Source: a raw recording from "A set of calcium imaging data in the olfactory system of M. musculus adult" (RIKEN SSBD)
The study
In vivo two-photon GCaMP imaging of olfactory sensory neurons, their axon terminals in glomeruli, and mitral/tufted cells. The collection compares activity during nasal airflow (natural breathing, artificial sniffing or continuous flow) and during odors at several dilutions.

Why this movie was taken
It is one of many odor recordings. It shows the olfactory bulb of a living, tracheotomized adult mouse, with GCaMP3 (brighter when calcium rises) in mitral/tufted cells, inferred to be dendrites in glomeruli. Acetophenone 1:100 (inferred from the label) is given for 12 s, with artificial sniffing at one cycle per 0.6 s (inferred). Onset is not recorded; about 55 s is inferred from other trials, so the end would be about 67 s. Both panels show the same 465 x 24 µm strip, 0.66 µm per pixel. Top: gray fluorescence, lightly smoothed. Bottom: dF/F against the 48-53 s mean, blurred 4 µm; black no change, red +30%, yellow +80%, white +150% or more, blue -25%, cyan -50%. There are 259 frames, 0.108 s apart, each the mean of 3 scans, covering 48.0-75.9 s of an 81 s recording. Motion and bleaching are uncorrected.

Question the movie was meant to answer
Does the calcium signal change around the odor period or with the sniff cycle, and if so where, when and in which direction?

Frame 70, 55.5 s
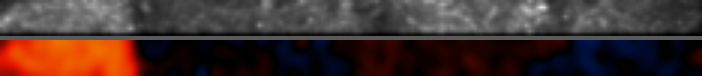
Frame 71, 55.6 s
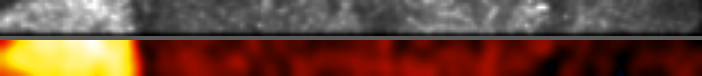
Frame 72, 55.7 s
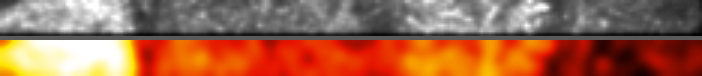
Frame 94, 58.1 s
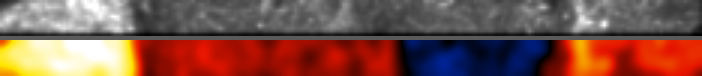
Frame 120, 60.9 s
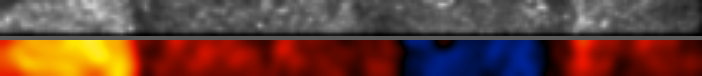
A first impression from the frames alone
The glomerulus that follows airflow is strongly excited for three sniffs, then suppressed for the rest of the odor. The domain rises to about +90% at 55.9 s, then +60% and +23% on the next two sniffs. It is near its mean at 57.5 s and below it from 58.1 s until after the odor, with sharp edges against elevated neighbors on both sides. Its airflow rhythm shrinks to roughly half. Odor-evoked suppression of mitral/tufted cells is known. Less expected is that nearly the largest initial response in the strip turns into a stable below-baseline state and nearly silences the existing airflow drive. Slow feedforward inhibition, presynaptic inhibition of sensory axons, or receptor adaptation or depolarization block at 1:100 are all possible; the movie cannot separate them.

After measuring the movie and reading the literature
An odor briefly excites, then suppresses, one glomerulus
In one mouse olfactory bulb field, one odor-processing unit that already pulses with clean airflow is strongly excited for the first two or three sniffs of acetophenone and then falls about 10% below its resting brightness until after the odor ends, in 4 of 4 trials; why is untested.

First the limits: this is one glomerulus in one field, seen in 4 of 4 trials of one odor and dilution. The tests that would assign a cause (sensory terminals, dilution series, drugs) cannot be run here, and the likely source paper could not be read.

Seen. Before odor this roughly 90 µm domain is the only one with a clear rhythm at the sniff rate (1.67 Hz). Acetophenone excites it to +89%, +61% and +23% on successive sniffs of the main movie. It crosses zero after about 2.2 s, averages -8% through the rest of the odor, reaches -14% at 68.2 s, just after the inferred odor end, and then recovers. Across four trials the odor mean is -7 to -13%. Baseline choice does not matter, and none of five other domains falls below baseline during odor.

Could processing make it? Frames average three scans (0.108 s against a 0.6 s sniff), the map is blurred 4 µm, and the strip is one optical plane with no motion correction. Averaging and blur cannot invert a 91 µm domain for 9 s. Shifts are below a pixel. Stray light from excited neighbors would hide, not create, a decrease. I checked this with bright-minus-dim contrast inside the glomerulus, using pixels picked from another trial: it falls 21-30% in 4/4 trials. A small change of focus affecting only this domain is not excluded, but recovery and repetition make it unlikely.

The rhythm. Raw amplitude falls to 17-44%. Flank subtraction had suggested that much of this was stray antiphase light; the in-focus test went against that, leaving 20-46%. So the rhythm falls by more than half but is not shown to vanish, and its phase during odor is too inconsistent to interpret.

Untested. Bulbar inhibition of output cells is my slight favorite: neighbors stay excited, and M/T suppression in PMC8578712 outlasted GABA-B block but not ionotropic glutamate block. Reduced sensory input is nearly as likely: PMC8059884 found suppressed M/T calcium nearly always matched by suppressed glutamate, and a large rhythm loss fits that too.

Known. The nearest paper opened, PMC8059884, reports biphasic glutamate responses in 3.5% of glomerulus-odor pairs; PMC11908152 reports suppression of M/T glomeruli rising with concentration. What remains is a clean, repeatable instance over a 12 s odor in a glomerulus whose airflow rhythm shrinks and returns in phase. Iwata et al. may already plot it.

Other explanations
1. Reduced sensory input (adaptation, OSN depolarization silencing, or receptor-level inhibition after a transient), about 40%. For: matched glutamate and calcium suppression and more adaptation at high odor (PMC8059884); the large rhythm loss. Silencing by repeated stimuli is shown for OMP-null OSNs, while heterozygotes adapted (PMC7198493). Against: adaptation to odor alone would return to the airflow baseline, so basal or mechanical firing must fall too (inference).
2. Axonal GABA-B inhibition as sole cause, about 8%. Against: M/T suppression survived a GABA-B blocker.
3. Depolarization block of M/T cells, about 3%. Against (inference): calcium would be expected to stay up.
4. Artefact (motion, focus, bleaching, averaging, neighbor light), about 4%. Against: borders, recovery, 4/4 repeat, in-focus contrast.

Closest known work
Nearest: PMC8059884 (opened, passages): biphasic (excited and suppressed) glutamate responses in 26/748 glomerulus-odor pairs (3.5%), pure suppression 7.2%, and matched M/T calcium. Same: biphasic glomerular dynamics over repeated inhalations. Differs: 3-4 s odors; the passages read do not single out glomeruli with a prior airflow rhythm. Left as new: a 12 s odor case in one glomerulus with a measured airflow rhythm that shrinks and returns in phase.
PMC8578712 (opened, passages): M/T suppression persists under GABA-B block, abolished by APV+NBQX; not this switch.
PMC11908152 (opened, passages): suppression grows with concentration in M/T glomeruli, acetophenone among the odors; about dose, not time.
PMC13116878 (opened, passages): basal glomerular activity partly airflow-driven.
PMC6597857 (opened, passages): inhalation-linked suppression in M/T cells, also to clean air.
PMC3610170, PMC7335155, PMC7198493 (opened, passages): M/T dynamics, OSN antagonism, OSN silencing; no same result in the passages seen.
PMC4585128 (abstract only): habituation of later responses after prolonged odor.

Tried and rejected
Results against readings: (a) 'Rhythm loss is mostly antiphase stray light': flank subtraction suggested it (34-75% residual), but the in-focus contrast still drops to 20-46%, so rejected as the main cause. (b) Odor-induced phase shift: raw -48 to -84 degrees; -15 to -24 after flank subtraction; in-focus 0, -63, -6, -26: inconsistent, not claimed. (c) 'Nearly silenced': residual exceeds null in 4/4, barely so in trial 28. (d) 'Exactly three sniffs': trial 26 shows one broad detectable peak; two to three is safer. (e) 'Nearly the largest initial response': G1 is larger and G2 larger in gray. (f) Below-baseline level as such is not unique: G1 is -0.05 to -0.07 after the odor, 4/4; only the during-odor drop is unique among the six domains. (g) Post-odor G3 exceeds pre-odor by 0.014-0.066, a small baseline drift or rebound.
Artefacts rejected: shift, saturation, duplicates, bleaching, baseline choice.

